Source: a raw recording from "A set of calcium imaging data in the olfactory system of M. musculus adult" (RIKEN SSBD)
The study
Two-photon calcium imaging in living adult mice of olfactory sensory neurons and of mitral/tufted cell dendrites, under controlled nasal airflow and odor presentation. Series vary airflow rate, odor, dilution, and periodic versus continuous airflow.

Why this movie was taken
It is one trial of a guaiacol series (1:1000, read from the file name) in a tracheotomized mouse. GCaMP3 (brighter when calcium rises) is in mitral/tufted cells, inferred to be seen as dendrites in glomeruli. Artificial sniffing is inferred at one cycle per 0.6 s. Exposure lasts 12 s; stimulus times are not recorded, and onset at about 55 s is only an estimate. Both panels show the same 489 x 24 µm strip, 0.66 µm per displayed pixel. Top: fluorescence, lightly smoothed. Bottom: dF/F against the mean of 48-53 s, 4 µm blur: black no change, red +30%, yellow +80%, white +150% or more, blue -25%, cyan -50%. Frames are 0.110 s apart, each the mean of 3 scans, from 48.0 to 75.9 s of an 81 s recording. There is no motion or bleaching correction and no detector offset subtraction. The trial was not chosen for its content and may be uneventful.

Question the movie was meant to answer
Does fluorescence in this strip change around the odor exposure and, if so, where, when, and with what relation to the sniff cycle?

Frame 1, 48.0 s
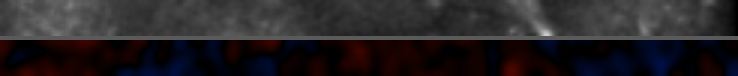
Mitral and tufted cells, the output neurons of the olfactory bulb, are being sampled here in a living mouse, probably where their apical dendrites branch inside glomeruli. Each glomerulus gathers axons from sensory neurons expressing one odorant receptor. Their glutamate depolarizes the tufts, and calcium enters through synaptic receptors and voltage-gated channels, brightening GCaMP3, while periglomerular and other interneurons can restrain or suppress the response. Because the trachea is opened, breathing no longer drives nasal airflow; the artificial sniff, about one per 0.6 s, does. The trial asks whether guaiacol recruits any of these glomeruli, and whether their calcium follows each sniff or builds across sniffs, since GCaMP3 is slow enough to blur such a rhythm.

The dendrites appear to be at rest. Hazy neuropil patches, the clearest roughly 80 µm across, are the right size for glomerular tufts, and a bright oblique process is probably a thicker dendrite; its brightness could reflect GCaMP3 content as much as calcium. Departures from baseline are weak, patchy and of both signs, and they do not fill any one tuft, so they look like photon noise or slight tissue movement, with perhaps some spontaneous or airflow-driven activity. One frame cannot show sniff coupling.

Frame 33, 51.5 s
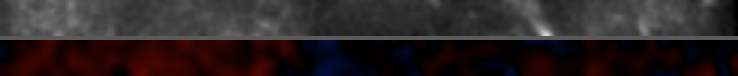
The mitral and tufted dendrites already carry a weak rhythm before the odor, at the pace of the artificial sniff. GCaMP3 in the neuropil on the left rises and falls by about 5-6% around its mean roughly every 0.6 s, cresting six times from 48.4 to 51.4 s; the view at 51.5 s is close to a crest. The tufts beyond the oblique process follow at about half that size, and the dim tissue before it at about 2%.

This qualifies the first note: photon noise cannot repeat so regularly. Sensory neurons can respond to airflow itself, and in other studies airflow drives about half of all glomeruli (PMC13116878), so the dendrites may be receiving a small airflow-driven input with each sniff. Movement contributes too: the oblique process brightens and dims by about 8% at the same pace and seems to shift sideways by a few tenths of a micrometer. The left neuropil has no such sharp edge, so movement explains its rhythm less well. Nothing yet exceeds this resting rhythm, so there is no odor response.

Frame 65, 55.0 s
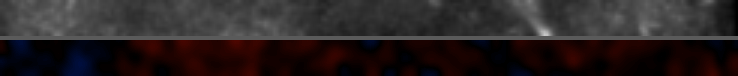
The mitral and tufted dendrites keep their weak sniff-paced rhythm, with brief extra activity in one tuft and no odor response by 55.0 s. GCaMP3 in the adjoining left neuropil crests about every 0.6 s, from 52.1 to 55.0 s, by 3-9%. At 52.1 s the leftmost tuft, roughly 65 µm of neuropil, rises further, to about 13%, and is back near its mean by 52.3 s. It rises again to 7-8% at 53.3 and 53.8 s, then dips to about 7-8% below baseline at 54.8-54.9 s before recovering.

The larger rise in one tuft would fit a short burst of common input on top of the airflow-driven rhythm, perhaps amplified by external tufted cells. However, the oblique process and the left neuropil brighten by about 9-10% at the same moment, so a slightly larger sniff-linked movement remains possible. The leftmost tuft follows the rhythm less regularly than the left neuropil, so the two probably belong to different units.

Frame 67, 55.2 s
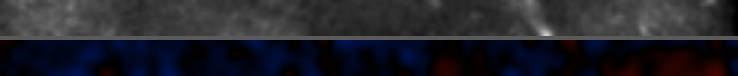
The mitral and tufted dendrites show no convincing odor response across the estimated onset. GCaMP3 in the adjoining left neuropil falls from about 4% above its mean at 55.0 s to 3% below it at 55.2 s, the same size and timing as the falling phase of its resting sniff rhythm. The dim tissue toward the oblique process shifts the same way. New inhibition is therefore unnecessary to explain the fall: a small airflow-driven input ebbing between sniffs, sniff-linked movement, or both, would do it.

At 55.2 s the tufts beyond the oblique process sit about 1% above baseline rather than in their usual trough a few percent below it. This is too small to count as activity.

Silence here does not exclude guaiacol sensitivity, since odor delivery, transduction and synaptic relay all take time.

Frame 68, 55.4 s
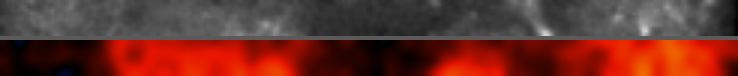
Several groups of mitral and tufted dendrites have switched on almost together, the first convincing response in this trial. Within about 0.1 s, GCaMP3 rises from baseline to an average of roughly 27-34%, and 40-50% at the strongest points, in the adjoining left neuropil, in a dim patch about 50 µm wide just before the oblique process, and slightly more in the tufts beyond it. The leftmost tuft reaches only about 3%, and the dim gap about 4%. Tissue movement is unlikely to explain this, because the jump is several times larger than the resting rhythm and is confined to separate territories.

Guaiacol has probably arrived with one inhalation: the rise begins on the expected upstroke of the 0.6 s rhythm. Sensory axons then release glutamate nearly synchronously, and the tufts depolarize and admit calcium. The selectivity fits glomeruli with different receptors, and the sharp border beside the leftmost tuft supports separate units. Small bright spots now standing out within responding neuropil are probably individual dendritic branches. Whether calcium persists or follows each sniff remains open.

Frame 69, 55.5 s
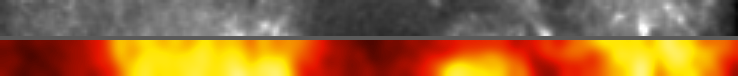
The responding mitral and tufted dendrites are still loading with calcium, and their response more than doubles in about 0.1 s. GCaMP3 averages about 70-80% above baseline, and up to 100% at the strongest points, in the adjoining left neuropil, the dim patch before the oblique process and the tufts beyond it. The left neuropil, weaker at 55.4 s, has caught up after nearly tripling, so that earlier ranking reflected timing or rise rate rather than final strength. Such a steep rise suggests near-synchronous receptor input followed by dendritic spiking, though GCaMP3's lag means calcium entry probably leads it.

The active territories keep their borders. The leftmost tuft and the dim gap now rise too, but only about 15-20%, perhaps from weak input, lateral excitation or out-of-focus light from active neighbours. The oblique process brightens less than the tufts, as expected if a thick shaft admits less calcium per volume, or belongs to a less active cell. The left area, about 125 µm wide, may hold two co-responding glomeruli.

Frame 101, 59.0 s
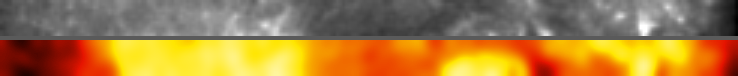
The mitral and tufted dendrites now respond to guaiacol with one calcium pulse per sniff, riding on a plateau that does not clear between sniffs. GCaMP3 in the left neuropil crests about every 0.6 s, six times from 55.6 to 58.5 s, swinging from roughly 70-85% to 120-135% above baseline once established. The patch before the oblique process and the tufts beyond it pulse in step. This suggests that each inhalation delivers a fresh burst of input and that dendritic calcium, or slow GCaMP3, does not recover before the next. The swing is several times the resting rhythm, far more than the movement of the oblique process could produce.

Averaged over each cycle, the tufts beyond the process peak first, near 112% at 56.0 s, and ease to about 84% by 59.0 s; the left neuropil and the patch peak near 57.0 s and lose only about 10%. The leftmost tuft crests at nearly 60% at 56.2 s, then settles to a cycle mean of about 20%, perhaps through adaptation or inhibition. The dim gap instead climbs to about 46% with little pulsing, so light spilling from its neighbours cannot be its main source.

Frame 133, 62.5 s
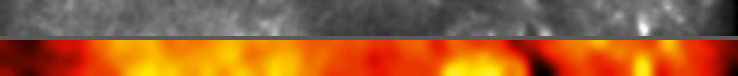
The driven mitral and tufted dendrites take up a burst of calcium with every sniff while the response runs down at territory-specific rates. GCaMP3 in the left neuropil makes six more pulses from 59.2 to 62.2 s, between about 65-75% and 110-120%, and the patch before the oblique process pulses between about 71-85% and 104-113%. Averaged over the cycle, both lose only about a tenth, whereas the tufts beyond the process fall from about 84% to 61%. Their bright branch falls almost in proportion, from 115% to 88%. Unequal adaptation of the sensory input could explain this, since glutamate input to different glomeruli is known to adapt, hold or grow over successive inhalations (PMC8059884); local inhibition may add to it.

The leftmost tuft holds near 20-25%. The process declines to about 18% on average, with slow drift possible.

The dim gap falls to under 30% at 60.0 s and recovers to almost 50% at 62.1 s, without the steady sniff pace of its neighbours. Its dendrites are probably driven less directly by odor-laden inhalation, or lie in a slower circuit path.

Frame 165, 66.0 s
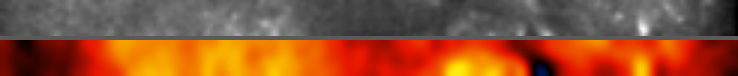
The mitral and tufted dendrites are still driven sniff by sniff 11 s after the response began, probably with guaiacol still present. GCaMP3 in the left neuropil gives six further pulses, falling to about 55-65% between sniffs and returning to roughly 100-110% at each crest; the view at 66.0 s lies in a trough. The patch before the oblique process pulses between about 62-71% and 94-104%. Averaged over the cycle both remain near 80%, so fresh calcium entry still nearly balances clearance. The tufts beyond the process have eased from about 61% to 47%, their bright branch in similar proportion, and their pulses now crest about 60 ms after those of the left neuropil. Slower input to those glomeruli could cause such a lag.

The leftmost tuft reaches 38% on one sniff near 64.6 s and otherwise stays near 15-30%. The dim gap drops from about 40% to 20% at 65.5 s, then recovers to about 30%, following neither neighbour.

A small spot at the lower end of the process dips about 10% below baseline only in the troughs and brightens again each sniff. Sniff-linked movement of a thin, bright shaft over slow drift fits better than lasting inhibition.

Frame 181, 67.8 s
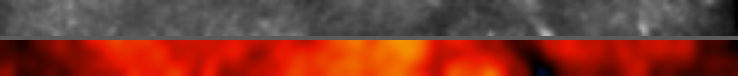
The mitral and tufted dendrites take two last full sniff-paced bursts of calcium, then lose their drive, probably because guaiacol ends near 67 s. GCaMP3 in the left neuropil climbs from about 58% to 100% at 66.3 s, falls to 57%, returns to 100% at 66.9 s and drops to 53%. These are the last of some twenty pulses in unbroken 0.6 s series since the response began. The patch before the oblique process and the tufts beyond it pulse too, while the gap hardly does, which argues against a general brightness artefact.

Only a small shoulder follows near 67.5 s, and the left neuropil sinks to about 30% by 67.8 s. Residual odor or a small airflow-driven input could produce that shoulder. The gap instead rises steadily from about 25% to 48%, perhaps excited at odor offset or released from inhibition by its neighbours; some juxtaglomerular neurons are known to respond to odor offset (PMC3578271).

The process's lower end brightens again near 67.5 s, keeping the pace it has held throughout, so whatever moves it with each sniff has not stopped.

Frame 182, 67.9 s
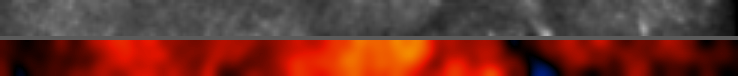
The mitral and tufted dendrites that were driven by guaiacol keep losing calcium, as expected if sensory input has stopped and pumps and exchangers are now clearing the dendrites. In about 0.1 s GCaMP3 in the left neuropil falls from about 30% to 20%, lowest in its inner half, the patch before the oblique process from about 34% to 27%, and the tufts beyond it from about 20% to 14%. The similar losses suggest a shared end of drive rather than one glomerulus being inhibited.

The dim gap holds near 46-48%, so it is now the most active territory. That fits delayed excitation or release from inhibition, though it is not proof of either.

The process's lower end dips to about 7-11% below baseline, which is the low phase of its own sniff-paced movement rather than a calcium loss. Because that movement persists, airflow has probably not stopped; if so, the next pulse would be due near 68.1 s, and its absence would strengthen the case that odor has ended.

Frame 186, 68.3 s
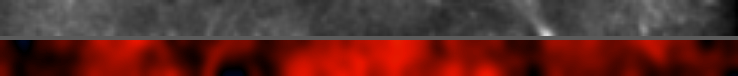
The responding mitral and tufted dendrites receive no strong new burst at the expected time near 68.1 s, which strengthens the case that guaiacol has ended. Airflow probably continues, because the oblique process still brightens and dims at the sniff pace, reaching about 17% at its lower end at 68.1 s after dipping below baseline at 67.9 s. The tufts beyond the process rise in step from about 14% to 20% and return, and the left neuropil pauses for 0.2 s before falling on. These small changes fit airflow-driven input, movement, or both.

GCaMP3 in the outer left neuropil eases to about 14%, with its outermost edge near 20%, while the inner half falls to about 9%, and around baseline in places. The patch before the process sinks to about 20%.

The dim gap now joins the decline, from about 46% to 26% in 0.4 s. That pace suits calcium clearance seen through slow GCaMP3, so its late rise was transient: a delayed excitation or brief rebound rather than lasting release from inhibition. It remains among the most active territories.

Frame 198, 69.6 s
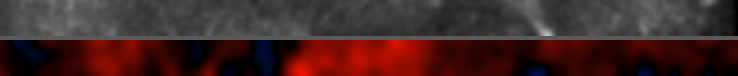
The dendrites in the dim gap take up calcium once more, mostly on their own, before the region settles toward rest. Their GCaMP3 rises from about 26% to 40% at 68.7 s, then falls to roughly 20% by 69.6 s. I was therefore too quick at 68.3 s to read the gap's decline as final. This peak comes about 0.9 s after the one at 67.8 s, so it does not keep the sniff pace. Its driven neighbours are in a trough when the gap begins to rise, so spillover of their light is unlikely; delayed excitation or rebound from inhibition fits better.

The tufts beyond the oblique process rise weakly to about 17% at 68.8 and 69.3 s, about one sniff apart, and fall to around 5% by 69.6 s. The left neuropil and the process's lower end rise at both times too. Airflow or leftover guaiacol could drive this, but sniff-linked movement is as likely.

The outer left neuropil fluctuates around 10-15%, while its inner half and part of the leftmost tuft sit near or below baseline, suggesting mostly completed clearance.

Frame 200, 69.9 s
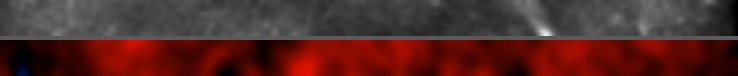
The mitral and tufted dendrites remain near rest after the odor, with only a weak, shared rise rather than a renewed response. GCaMP3 in the tufts beyond the oblique process climbs from about 5% to 13% over 0.2 s, the outer left neuropil from about 6% to 15%, and the inner left neuropil from near baseline to about 9%. This comes 0.5-0.6 s after the previous weak rise, the third in a row at the sniff pace, so airflow or residual guaiacol may still evoke a little input with each sniff.

The process's lower end brightens again too, from about baseline to 18%, which keeps sniff-linked movement equally plausible. The inner neuropil's rise with each cycle gives no sign of lasting inhibition there.

The dim gap does not join the rise: most of it eases slightly, from about 20% to 17%, while its border with the left neuropil stays slightly above 20%. Its dendrites are probably still clearing calcium from their own late activity.

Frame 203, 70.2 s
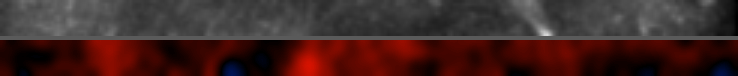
The weak shared rise fades within about 0.3 s, leaving the mitral and tufted dendrites close to rest. GCaMP3 in the tufts beyond the oblique process drops from 15-20% to roughly 10% or less, and the inner left neuropil returns to baseline, with a small spot below it. The process's lower end peaks near 25% at 70.0 s and falls to under 10% by 70.2 s. GCaMP3 reports calcium clearance more slowly than that, so sniff- or heartbeat-linked movement now looks likelier than the residual sensory input I treated as equally plausible at 69.9 s, although a small calcium component could be mixed in.

The dendrites at the border between the dim gap and the left neuropil behave differently: a patch about 20-25 µm wide holds near 25-30% throughout, while the rest of the gap eases. That steadiness suggests real residual calcium, probably from the gap's late activity clearing slowly or from weak continuing input, though slow drift is possible.

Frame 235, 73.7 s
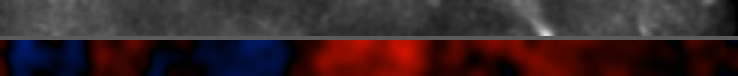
The driven mitral and tufted dendrites finish settling, keeping only a weak rhythm at the sniff pace. GCaMP3 in the tufts beyond the oblique process and the patch before it stays at or below about 10-14%, cresting roughly every 0.6 s. The left neuropil pulses by about 3% of its brightness, weaker than the 6% before the odor, while the process's lower end still swings by about 9%. Because that movement has not shrunk, part of the left rhythm was probably real airflow-driven input, now reduced, perhaps by sensory adaptation.

At the border between the dim gap and the left neuropil, GCaMP3 declines gradually from about 20% to 5% over 3.5 s. That pace fits weakening input or slow calcium clearance, though drift could mimic it.

The inner left neuropil drifts only to about 2-4% below baseline on average, with troughs near 6%. This is too little to claim lasting inhibition; bleaching or drift would do the same.

The rest of the gap stays near 13-17%, then reaches about 22% at 73.5 s as the leftmost tuft slips below baseline. Independent activity in the gap's dendrites or a focal shift could explain this.

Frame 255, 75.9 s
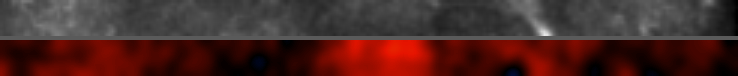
The dim gap's dendrites stay intermittently active long after the driven glomeruli have settled. Their GCaMP3 falls to about 12% by 74.0 s, returns to 18% near 74.6 s, dips to roughly 6% at 75.1 s, then climbs to about 24%, and nearly 30% locally, by 75.9 s, filling the territory. These rises do not keep the sniff pace. Guaiacol has probably been gone for some 9 s, so spontaneous input is likelier than leftover odor, though a focal shift remains possible.

The leftmost tuft recovers from about 8% below baseline at 73.9 s to 10% above it at 75.4 s. Bleaching cannot reverse like this; weak spontaneous input or a slow focal shift could. The inner left neuropil stays within a few percent of baseline, slightly below it on average. The gap's last rise coincides with small rises in these neighbours, so there is no sign that their quietening releases it.

The tufts beyond the oblique process still crest and dip by a few percent about every 0.6 s, and the process's lower end swings between about baseline and 20% with them, so sniff-linked movement is as likely as sensory input.

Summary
Mitral and tufted cells extend dendritic tufts into glomeruli, where sensory axons sharing one odorant receptor excite them, calcium enters and GCaMP3 brightens; local interneurons shape the response. Until 55.2 s the tufts showed only a weak rhythm at the sniff pace, about 6% in the left neuropil. At 55.4 s the left neuropil, the patch before the oblique process and the tufts beyond it rose together, reaching about 70-80% within another 0.1 s. They then gave one calcium pulse per 0.6 s sniff, about twenty in all, on a plateau that implies continuing input. Averaged over each sniff, the left neuropil and the patch fell from about 110% to 80% by 66.6 s, while the tufts beyond the process fell from 112% to 46%. The leftmost tuft responded weakly and settled near 20%. The dim gap was recruited slowly, to about 46% at 59.0 s, with little pulsing. After 67.0 s drive faded, probably because guaiacol ended; GCaMP3 fell with a time constant near 0.6 s, and by about 70 s the driven territories were near rest. The gap stayed intermittently active, including at 75.9 s.

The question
Answered for this trial. Fluorescence clearly changes around the estimated exposure: it starts between 55.25 and 55.4 s in three territories separated by weakly responding tissue, lasts about 12 s, and collapses after 67.0 s, matching a 12 s odor. The response is sniff-paced. The left neuropil and the patch pulse about every 0.60 s from 55.6 to 67.0 s, and this rhythm accounts for about 90% of their fast variation. The swing is about ±20-25% of resting fluorescence, four times the pre-odor rhythm in the left neuropil and about eight times in the patch. Tissue movement at the same pace exists, as the oblique process shows, but its fractional size stays near 7% before and during odor while that of the driven neuropil doubles or more; the gap barely pulses. The rhythm is therefore mainly calcium during the odor, whereas the weak rhythms before and after may mix airflow-driven input and movement. Without a recorded sniff signal, the phase relative to inhalation cannot be given, and one trial cannot show repeatability.

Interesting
1. The dim gap follows its own course: slow recruitment without clear sniff pulses, about 48% at 67.8 s while its neighbours fall, 40% at 68.7 s, and irregular later rises. It could contain dendrites excited late, at odor offset, or released from inhibition; offset responses are known in juxtaglomerular neurons (PMC3578271). Fairly sure the signal is separate, unsure of the cause. Test with repeated trials, a calcium-insensitive reference label and local GABA receptor block.

2. Strongly driven territories differ in decline and timing under the same odor. The tufts beyond the process lose more than half their response, and their pulses come to lag those of the left neuropil by about 60 ms. Input-specific adaptation and latency could explain this, since glutamate input to mitral and tufted dendrites varies in both (PMC8059884); local inhibition is an alternative. Sure of the decline, moderately of the lag, which is shorter than a frame. Test by imaging sensory axons and dendrites together at a higher rate.

3. The sniff rhythm of the left neuropil is weaker after the odor (about 3%) than before it (about 6%), although the process moves as much as before. Airflow responses of its sensory neurons may have adapted. Low to moderate confidence, since movement affects both. Test with odor-free airflow trials and motion correction.

